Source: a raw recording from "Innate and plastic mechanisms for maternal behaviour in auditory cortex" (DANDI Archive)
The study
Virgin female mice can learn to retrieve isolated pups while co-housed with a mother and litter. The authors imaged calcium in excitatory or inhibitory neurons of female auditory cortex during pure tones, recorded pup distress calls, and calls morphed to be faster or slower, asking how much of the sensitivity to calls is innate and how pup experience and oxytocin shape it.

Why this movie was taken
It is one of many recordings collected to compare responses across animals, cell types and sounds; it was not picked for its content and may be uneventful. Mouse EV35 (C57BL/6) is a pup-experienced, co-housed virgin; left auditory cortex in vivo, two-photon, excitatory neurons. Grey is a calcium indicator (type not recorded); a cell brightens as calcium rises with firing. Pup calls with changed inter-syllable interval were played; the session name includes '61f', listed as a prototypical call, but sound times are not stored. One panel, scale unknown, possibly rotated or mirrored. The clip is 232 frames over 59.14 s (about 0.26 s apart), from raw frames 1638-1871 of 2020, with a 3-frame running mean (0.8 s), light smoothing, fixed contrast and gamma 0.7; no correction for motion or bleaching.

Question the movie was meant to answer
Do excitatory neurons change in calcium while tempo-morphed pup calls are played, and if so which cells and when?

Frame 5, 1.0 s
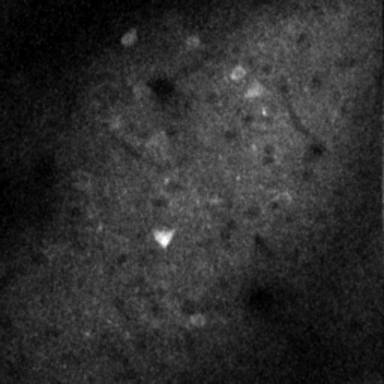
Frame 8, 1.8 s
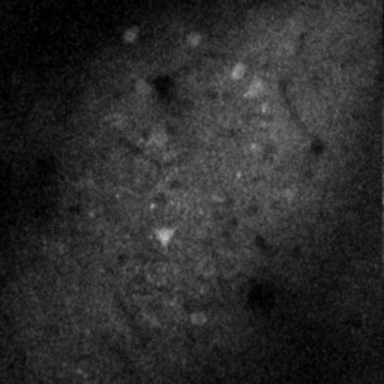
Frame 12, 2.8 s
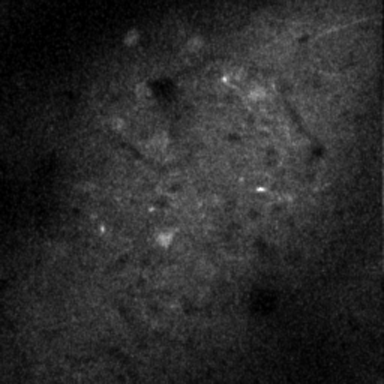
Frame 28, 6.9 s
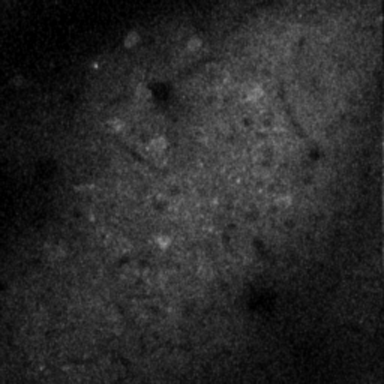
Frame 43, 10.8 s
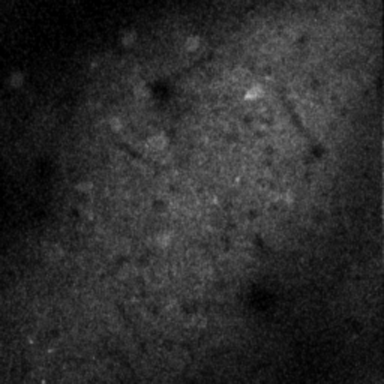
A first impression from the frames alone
Two distant excitatory neurons and the neuropil co-activate about every ten seconds. Seen: the two somata rise together six times (onsets near 0.5, 10.5, 21.0, 31.2, 41.1 and 51.7 s), each time with a small neuropil rise, while vessels and holes keep their layout. Established: spikes admit calcium quickly and it clears more slowly, which matches the transient shape. Inference: regularly repeated input, most likely the played calls. A broad neuropil rise with so few somata would mean widespread afferent activity recruiting few cells above threshold.

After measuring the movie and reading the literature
Two auditory neurons fire on a 10-second schedule
In one pup-experienced mouse's auditory cortex, two of about 69 active spots (both nerve cell bodies) brighten about every 10.2 seconds, with a small rise in the tissue around them; played pup calls are the likely cause, but the call times are not stored.

The decisive test cannot be run: call times, silent periods and the full recording are not available. The schedule is seen; its cause is inferred.

Two distant neurons in the auditory cortex of a pup-experienced mouse brighten six times in 59 s. A blind threshold finds 6 of 6 events in B and 5 of 6 in A, with none elsewhere; A's missing event is present but weak. Successive events are about 40 frames apart (10.2 s), far more regular than chance. These are 2 of 69 active spots in the field. Bright pyramidal cells that fire vigorously ignore the schedule. I first counted further weak sites, but most fail blind detection here.

Tissue around them rises by 2.7-5% in all six trials, and 34 of 41 tiles rise every time. However, only 6 of 12 neuropil peaks are on schedule, and one of equal size comes at 14.6 s. The neuropil is therefore partly scheduled and partly spontaneous. Vessels exclude an additive light leak, not a small proportional gain change.

In a second recording of the same field (rec_15980558), B repeats in 5 of 6 trials and D, a weak cell in the first movie, in 6 of 6, again at 39-41 frames. A repeats strongly in only 2. A third recording of the field, with different calls, shows no schedule, although focus is similar. No movie from two other mice passes the criterion; one spot in EV17 comes close. The claim covers one mouse and two of its three recordings.

Near-exact whole-frame spacing in two recordings points to a trial clock (about 95%), most likely the calls (about 85%). A free 0.1 Hz rhythm should drift. A trial-locked noise or startle stays possible; y shift is marginally locked in the main movie (p = 0.047), but the last four events occur with a steady image. The running mean can blur onsets by a frame but not create this rhythm.

A and B share timing, not strength (r = -0.05 in the second recording). Tuning and variability cannot be separated without trial identities.

The nearest paper I opened, PMC7459331, already shows few, reliable sound-responsive neurons amid a weakly responding population. The source abstract already reports excitatory responses to tempo-varied calls; its text could not be read. This is a real but expected result of the experiment. 'Widespread input recruiting few cells' remains untested.

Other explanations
1) Trial-locked non-call cue, equipment noise, startle or movement: about 8%. The main y shift is marginally higher after onset (p = 0.047), though speed and x shift are not, nor any shift in rec_15980558; no behaviour video. 2) Intrinsic rhythm near 0.1 Hz: about 4%. For: similar frequency, neuropil takes part, half of neuropil peaks are off schedule. Against: near-exact 40-frame gaps in two recordings; bright pyramidal cells, top cell and left cell unlocked (p 0.70-0.96). 3) Motion or focus as source: about 1% for somata; the last four events occur with shifts under 1 pixel. 4) Light leak: an additive leak should raise vessels by tens of units and does not. A proportional gain change of 4% would be only about 4 units in the vessels, so vessels cannot exclude it for neuropil; but somata rising 0.25-2.6 dF/F0 independently exclude it for them. About 1%. 5) Neuropil as blurred light from out-of-focus somata: cannot be excluded.

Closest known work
Nearest paper opened: PMC7459331: about 5-7% of mouse auditory cortex L2/3 cells give large reliable responses to a trained sound while most respond weakly. Same: few reliable cells; differs: trained reward sounds. PMC11538960 (opened): two-photon responses to USV syllables, most cells responding to one; juveniles. PMC5830453 (opened): neurons responding to pup calls in naive mice and mothers; patch recordings. PMC4073926 (opened): rat A1 selectivity among USVs and effects of tempo; electrodes. PMC8387235 (opened): auditory cortex responses to played pup calls increase in co-housed virgins; tetrodes and photometry. PMC7677212 (not openable; abstract in record): same data. Abstract only: PMC2214813 (sparse sound responses), PMC12715225 (0.1 Hz vasomotion). Left as new: only the recovered 40-frame schedule for these two files, a technical detail.

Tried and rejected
Processing: a 3-frame running mean blurs onset by about one frame and weakens fast detail but cannot make a 40-frame period; gamma was undone; single-plane movie, no projection. Frame differences show no duplicated frames; at most 0.17% of pixels saturate. Whole-frame difference does have its best period at 40 (14% of variance), as the signal itself predicts; a codec rhythm would not be confined to two somata and was not separately tested. The excerpt holds only 6 of roughly 50 trials, so reliability across the recording is unknown. 
Other animals: rec_15980506 (EV17) has one spot at (156,69) with 0.38 at 40 frames against 0.23 at the best other period; it misses the 0.4 cut, so weak locking there is not excluded. In the pixel scan 40 frames also ties as that movie's top period (0.42). Motion, chance, and general network bursts were tested and rejected for the two somata. Corrected from my first draft: the wrong lower limit for vessel change (-18, not -15), the claim that several further sites lock, and the strength of A's repeat.

